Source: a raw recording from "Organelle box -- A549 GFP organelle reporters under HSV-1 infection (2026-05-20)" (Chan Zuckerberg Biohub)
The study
An archive collection of live A549 human lung adenocarcinoma cells, each well carrying one GFP-tagged organelle marker, uninfected or infected with mCherry-tagged herpes simplex virus 1 (HSV-1) at MOI 3. For this marker there are 16 infected fields (well B2) and 9 uninfected fields (well A2); fields of one well may overlap and are not independent replicates.

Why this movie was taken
It is one infected field from well B2, not chosen for what it shows, and may be uneventful. Top left: GFP-GOLGA2, a Golgi apparatus marker (maximum projection, which may not span the cells' whole depth). Top right: label-free phase, one plane. Bottom left: the virus's mCherry, which fills infected cells, one plane. Bottom right: Hoechst (DNA), one plane. Spinning-disk confocal, 0.349 µm per pixel; 8 frames at 0, 3, 6, 9, 12, 15, 18 and 21 h after virus was added. Cells can move, divide or detach unseen between frames. Fluorescence is reduced in size and shown at gamma 0.7 with fixed contrast; the brightest parts can saturate. Bleaching, drift and focus are not corrected.

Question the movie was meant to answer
None is stated for this field; it allows one to ask whether, and when, Golgi marker distribution, cell shape, nuclei and viral mCherry signal change after virus addition.

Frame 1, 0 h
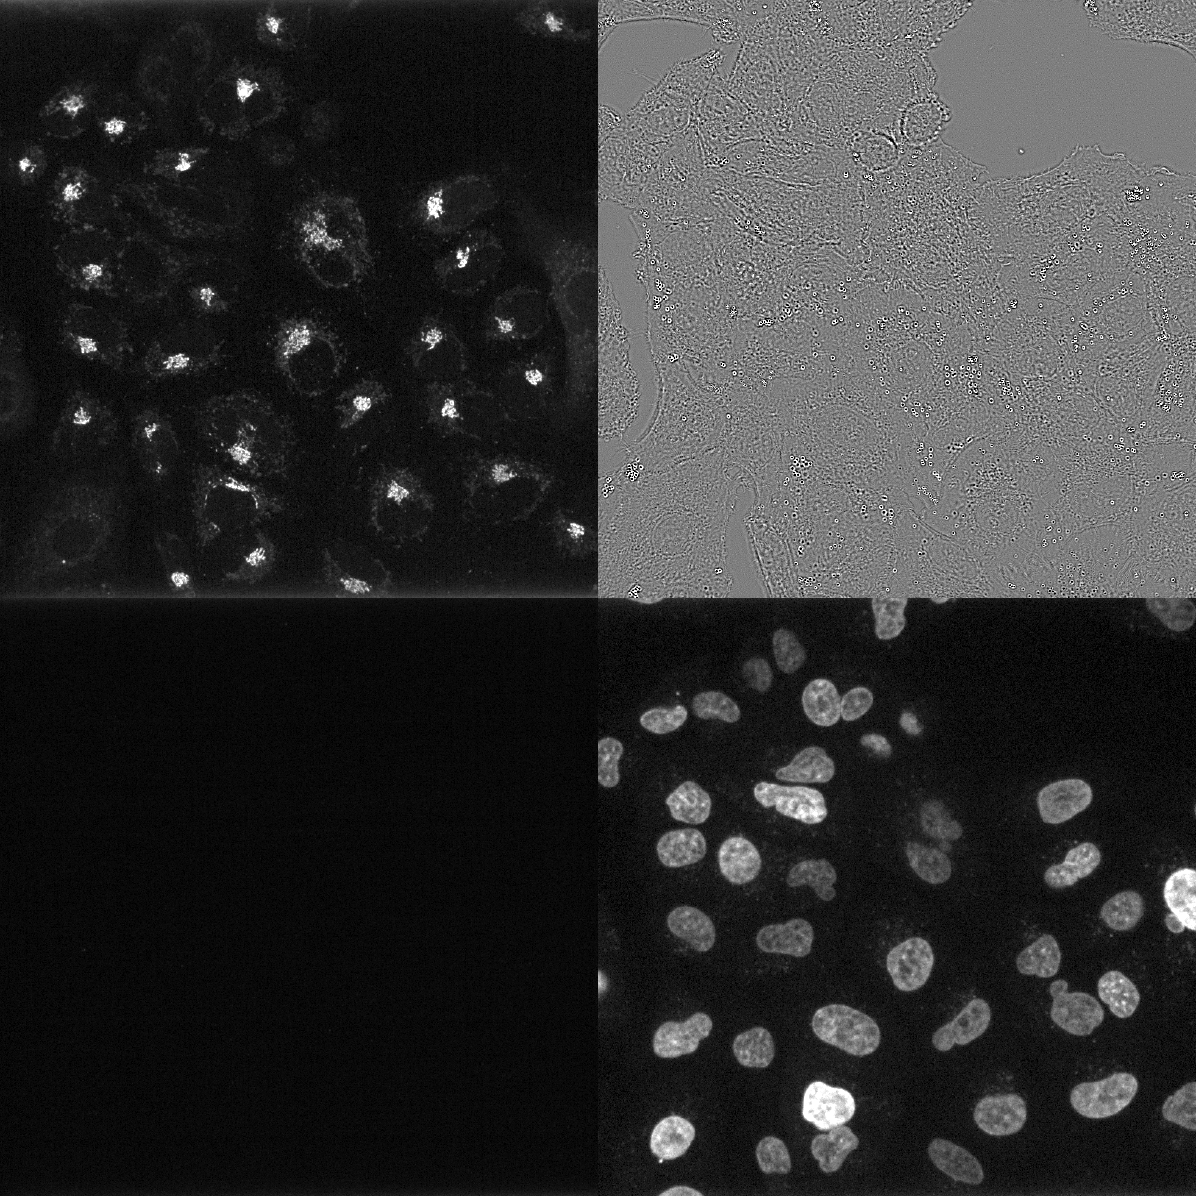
These A549 lung epithelial cells hold their Golgi as a compact ribbon of linked cisternal stacks. GFP-GOLGA2 (GM130), a cis-Golgi matrix protein, reports it; GM130 helps tether incoming ER-derived vesicles and maintain the ribbon, while microtubules and dynein gather the stacks near the centrosome. HSV-1 depends on this geography. In other work, its capsids travel along microtubules to the nucleus, where viral DNA is copied, and new particles later gain glycoproteins and envelope from Golgi, trans-Golgi and endosomal membranes. HSV-1 has been seen to scatter the Golgi in other cell types, so the experiment can ask whether that happens here and whether it accompanies viral gene expression.

At 0 h the cells look uninfected. Most have one dense GOLGA2 cluster beside the nucleus, with fainter puncta around it in some; a few large cells have looser ribbons, and several express little marker. The cells lie flat and joined in sheets with open gaps, and their nuclei, oval to lobed, show textured chromatin. Two adjoining rounded cells with small nuclei and only faint, diffuse GOLGA2 are probably finishing mitosis, when the Golgi normally disperses, though early death is possible. No mCherry is detectable, as expected before viral expression; this does not exclude virus already bound or entering.

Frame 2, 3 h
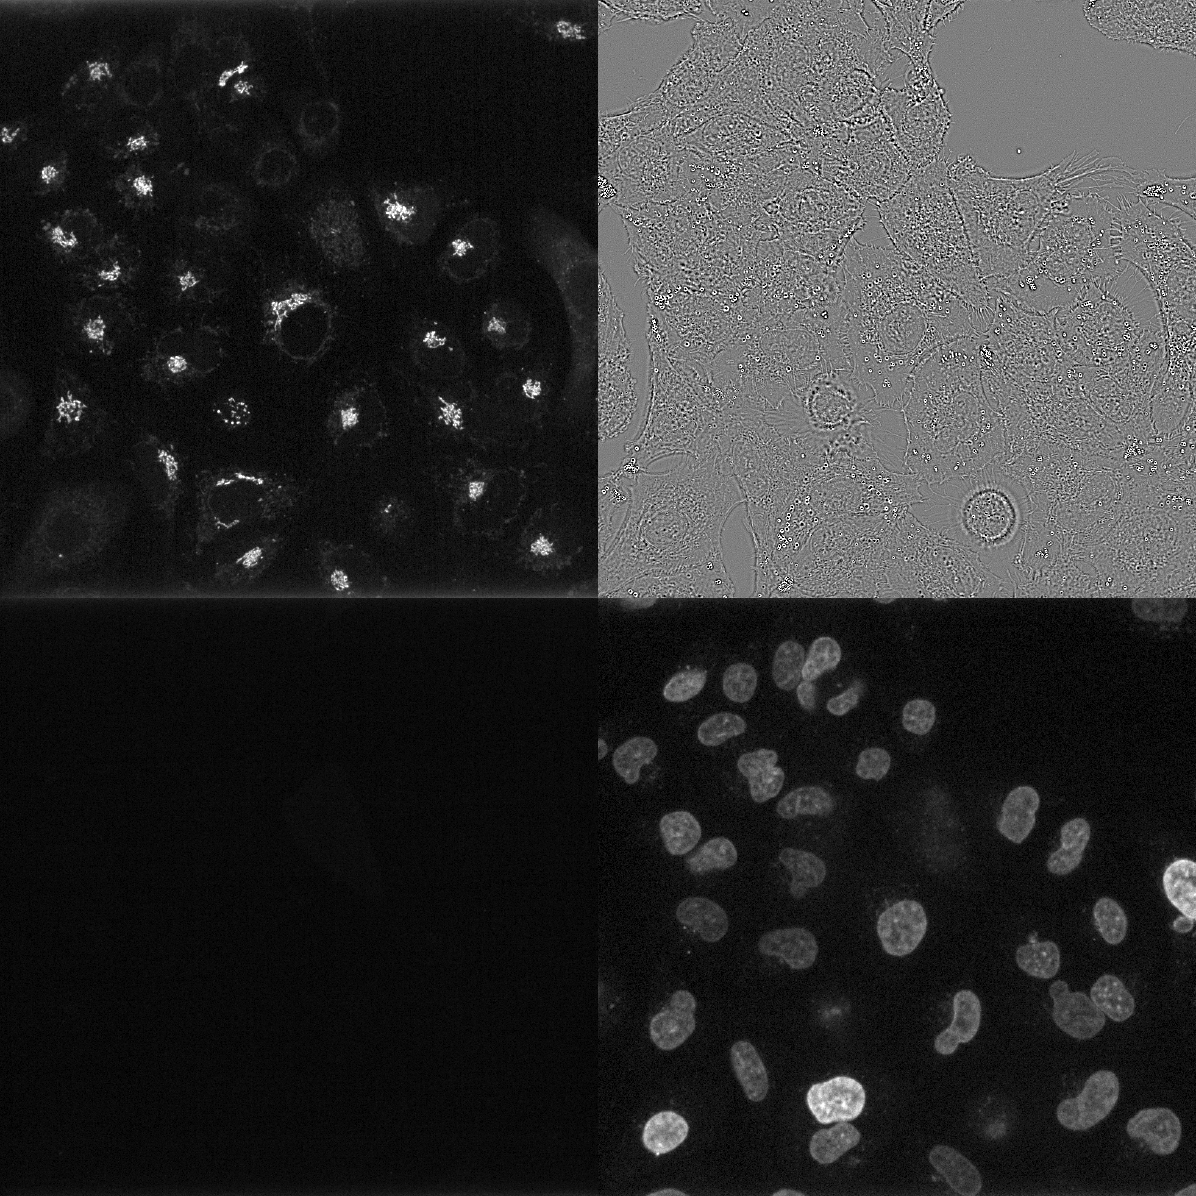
Most cells still look uninfected at 3 h, keeping a compact GOLGA2 ribbon beside an intact nucleus, while the cell cycle carries on. The two rounded cells from 0 h have flattened and now have larger, round nuclei, which supports late mitosis over early death. Neither shows a bright Golgi cluster, probably because both express little marker.

Two other cells have rounded up, probably entering mitosis. One has broken its ribbon into a ring of discrete GOLGA2 puncta; the other keeps only faint signal and a few spots. In other work, mitotic kinases phosphorylate GM130 and GRASP proteins, unlinking the stacks. Their blurred Hoechst, consistent with DNA lifted out of plane, prevents staging, so early death remains possible.

One large, flat cell may be the first to express viral genes. Barely detectable mCherry fills its outline, its loose Golgi has become diffuse fine puncta, and its Hoechst signal has faded to a haze. Infection could link these changes, but nuclear damage or a focus shift could also explain the haze.

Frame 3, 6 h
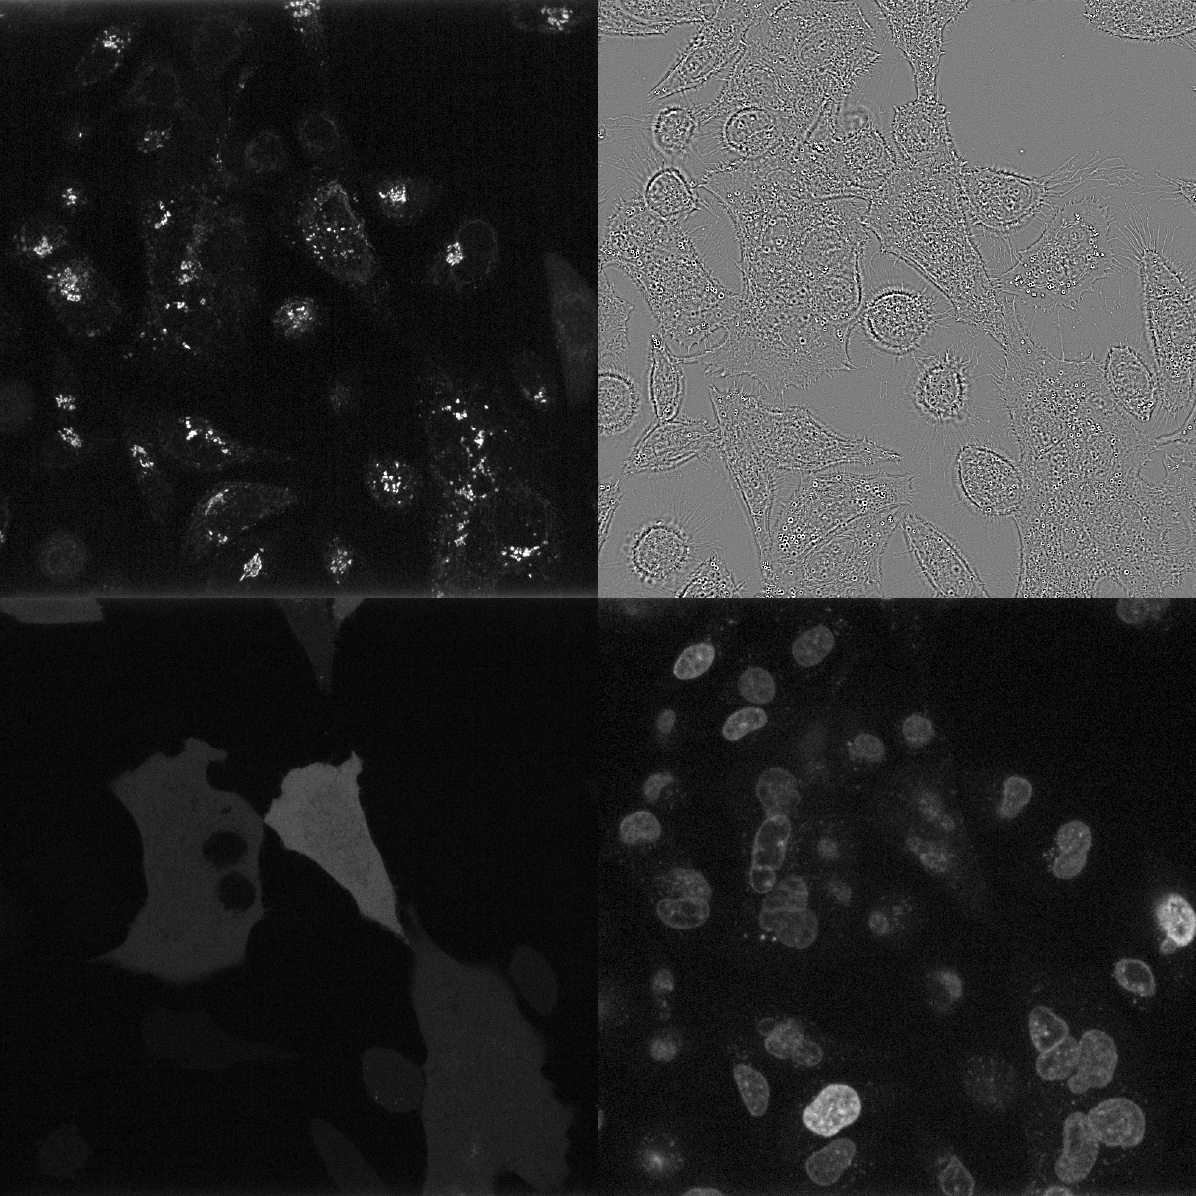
HSV-1 has now taken hold in much of the field, and infected cells appear to have fused. mCherry fills two broad territories evenly, with no internal borders in phase. Nuclei that lay apart at 3 h, several beside their own compact ribbon, now sit in touching groups within each territory among many separate GOLGA2 fragments. That suggests syncytia, probably made when viral glycoproteins on one cell's surface merge it with its neighbours. Overlapping cells would be less likely to share one even mCherry level. The fragments may combine several cells' ribbons with virus-driven dispersal.

The flat cell suspected at 3 h is now the brightest for mCherry, supporting early infection; its fine Golgi haze has coarsened into scattered puncta. Several nuclei have chromatin pushed to a rim, as expected when viral replication compartments expand, though these are unlabelled here.

Many cells have retracted or rounded, leaving thin fibres, and some lack detectable mCherry. Uninfected cells in the same experiment stay spread apart from a few dividing ones, so rounding probably belongs to infection before the reporter shows.

The cell that had ringed its Golgi puncta at 3 h has flattened without an evident sister; its nucleus is now a cluster of lobes, so its division probably failed.

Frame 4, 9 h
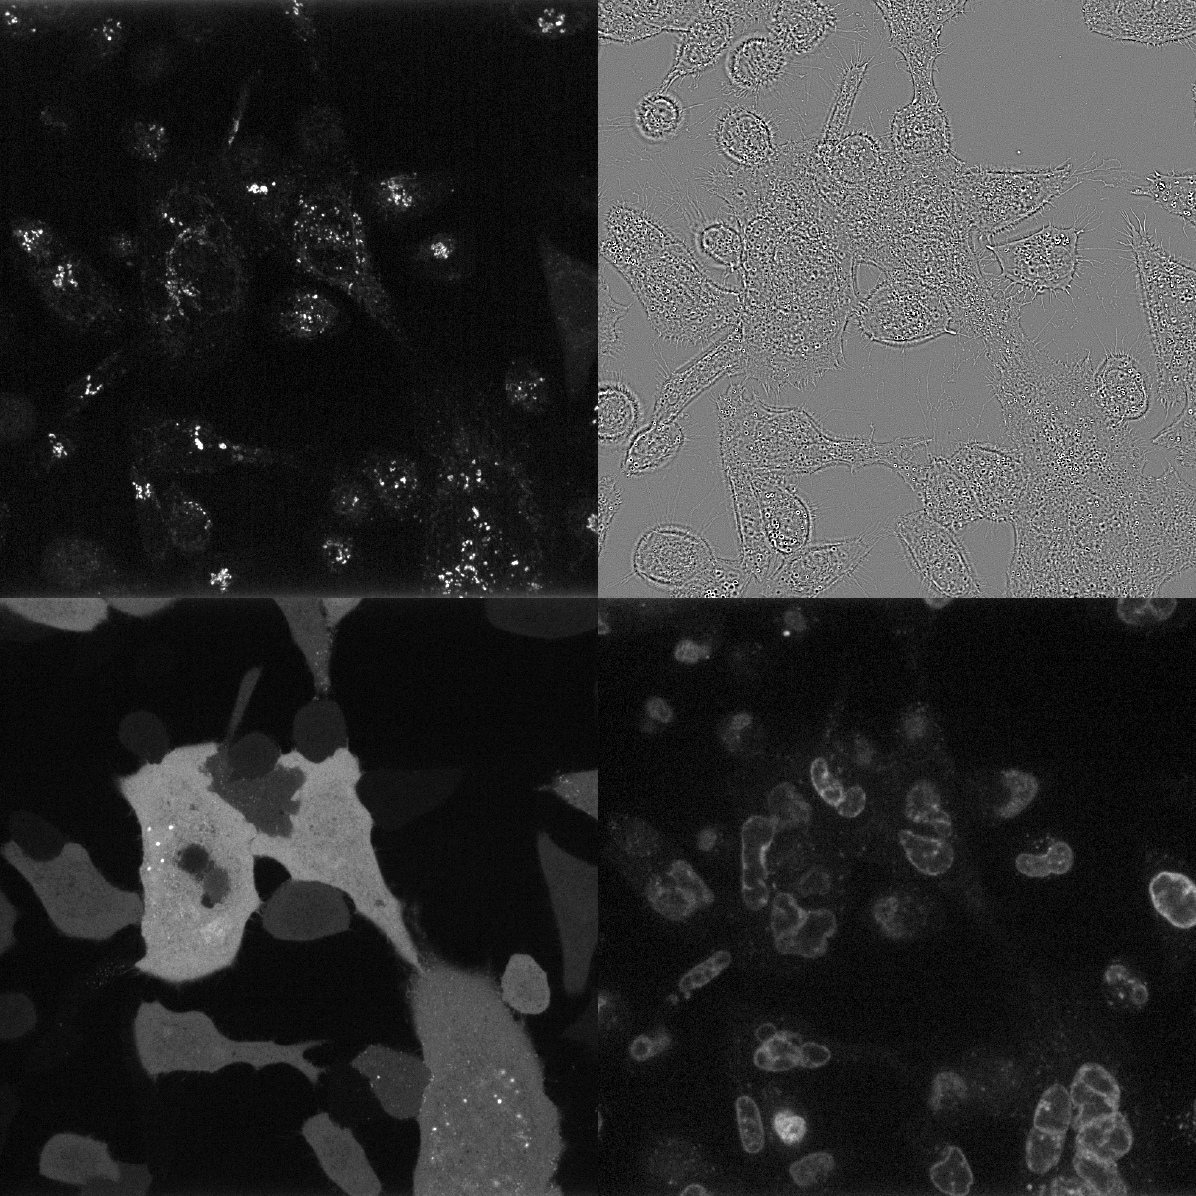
Viral expression has now become detectable in most of the field, with mCherry over roughly 70% of the distinguishable nuclei compared with about a quarter at 6 h. The first broad territory has risen about sixfold and now matches the flat first expresser across a narrow neck. Mixing of cytoplasm could do this, but the flat cell has itself more than doubled, so independent catch-up is at least as likely. The other broad territory is dimmer, with a sharp step where it touches the bright cell's tail. Inside that dimmer territory, two groups of nuclei have drawn into one cluster and the GOLGA2 fragments have gathered among them, as expected if several cells share one cytoplasm and microtubule network. Small dark areas inside the first territory coincide with faint nuclei, probably unfused cells above or below it.

More nuclei show rimmed chromatin and dim interiors, consistent with expanding replication compartments. The flat cell's haze has resolved into rimmed nuclear profiles, which weakens the earlier suggestion of nuclear damage.

Several rounded cells and the triangular cell beside the flat cell are only just mCherry-positive, and the triangular cell keeps a clustered Golgi. Dispersal therefore probably follows the onset of viral expression in many cells. One Hoechst-bright cell still without mCherry has rounded, and its nuclear profile has shrunk to less than half its 6 h area.

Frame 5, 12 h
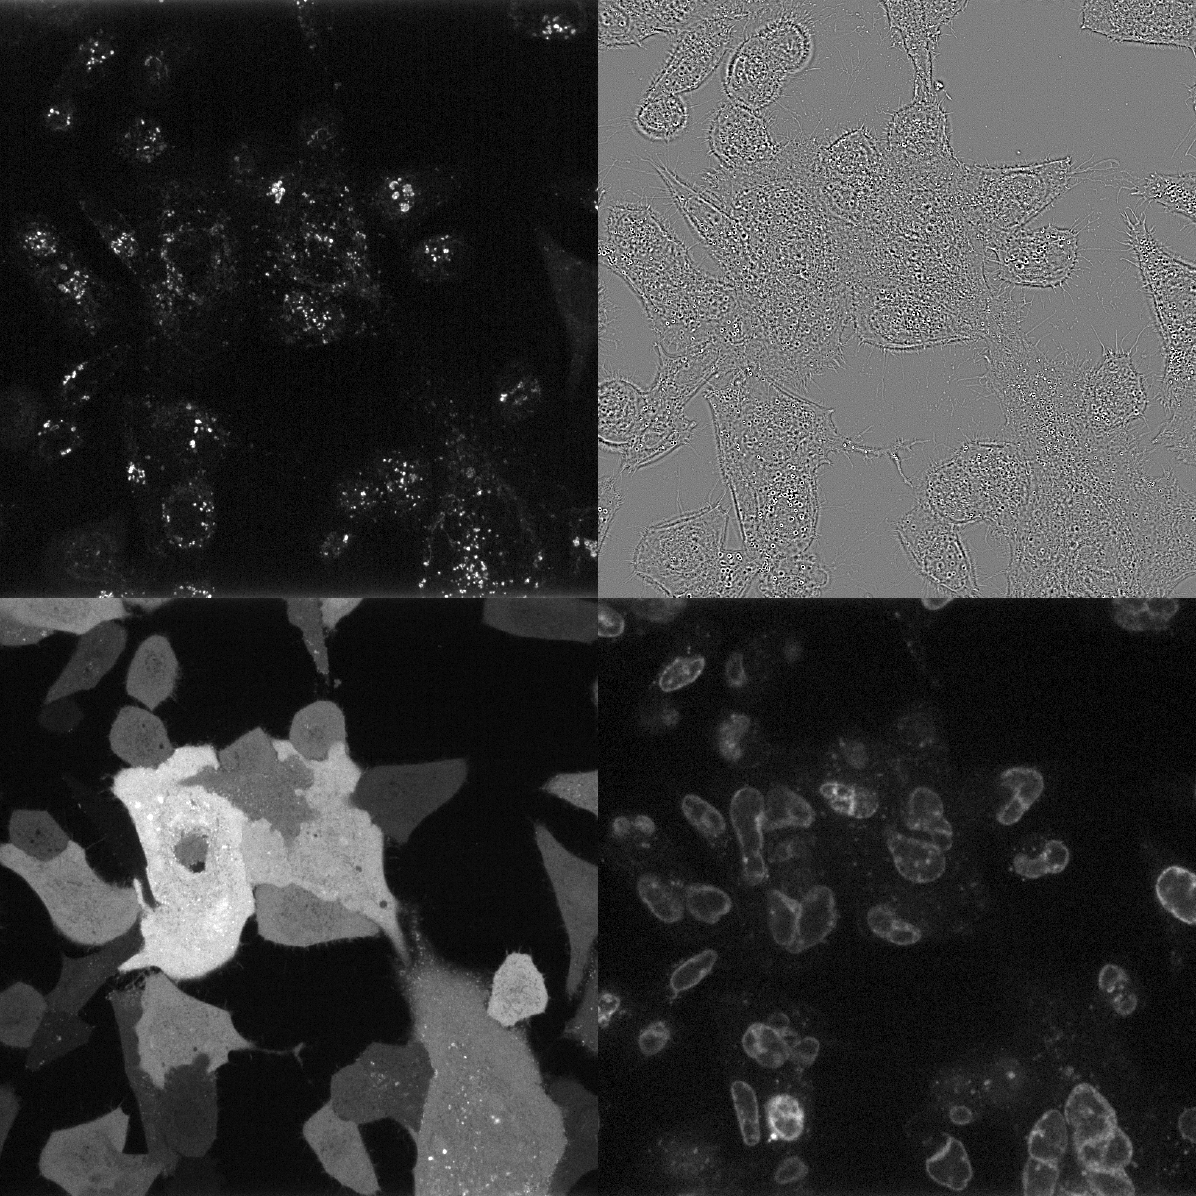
Viral expression keeps rising, and it separates two cells whose mCherry matched at 9 h. The broad territory is now about 40% brighter than the flat cell that first expressed mCherry, with a sharp step where they meet; freely mixing cytoplasm should have evened out, so their earlier match was probably independent catch-up. Neighbours with different levels keep distinct borders elsewhere, so the flat cell's dispersed Golgi cannot be put down to merging with this territory.

Cells that were barely positive at 9 h, including the triangular cell and several rounded ones, have brightened severalfold, and the Hoechst-bright cell has spread again and become faintly positive. Some of the other rounded cells have flattened too, so rounding was reversible rather than the start of death in them. Several nuclei now show rimmed chromatin around a dim interior.

GOLGA2 has loosened into separate puncta in more cells, notably the oval cell beneath the flat cell, as its mCherry rose. That supports dispersal without fusion, probably as viral proteins disturb Golgi linkage or microtubules; respreading may also open up clusters. One small, well-attached cell below the triangular cell is an exception: its compact Golgi has broken into several pieces and its chromatin is becoming rimmed, yet it has no detectable mCherry. It may be infected without visible reporter, so mCherry negativity does not prove a cell uninfected.

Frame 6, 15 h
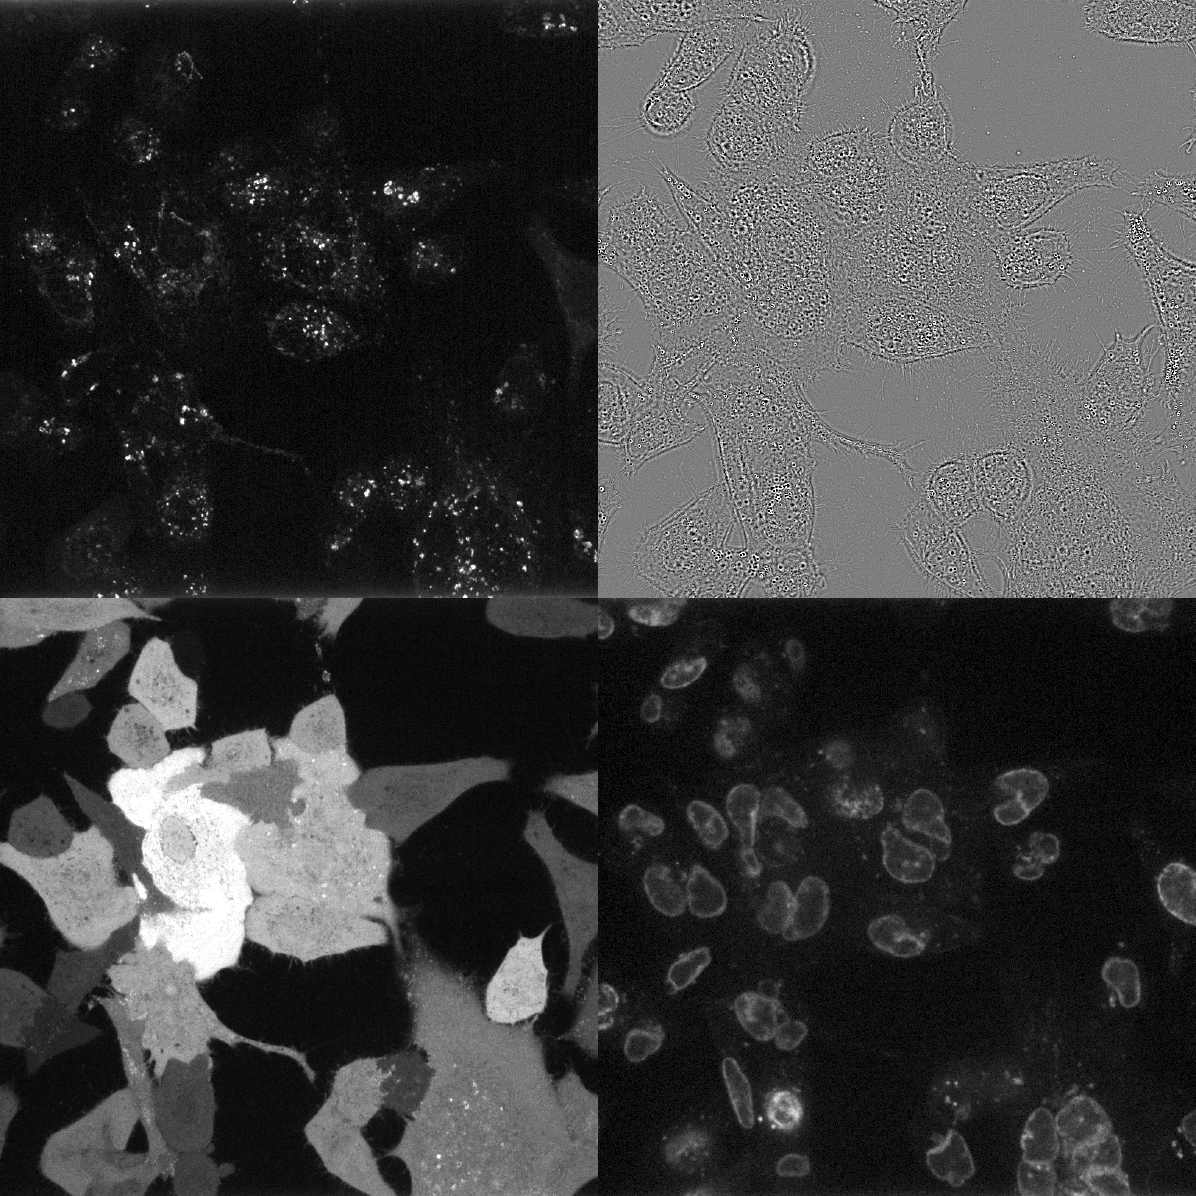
Viral expression is now catching up in late cells, while the first expresser has levelled off. The flat cell's mCherry barely changes, but the adjoining territory brightens until its display saturates, and the late expresser enclosed within that territory now fills with mCherry too. The oval cell beneath the flat cell has almost matched its level, yet a seam still separates them, so independent catch-up fits better than fusion.

Infection is not killing most cells yet: they remain attached, and some spread or extend processes. Many nuclei keep the rimmed chromatin expected around replication compartments. One nucleus above the flat cell has become granular, possibly from chromatin fragmentation or a focus change.

A compact GOLGA2 cluster near that nucleus has loosened into puncta, and a few fine GOLGA2 threads appear in the brightest territory, perhaps Golgi tubules. The triangular cell keeps clustered Golgi despite rising mCherry, so viral expression alone does not set when dispersal happens; timing or viral dose may differ between cells.

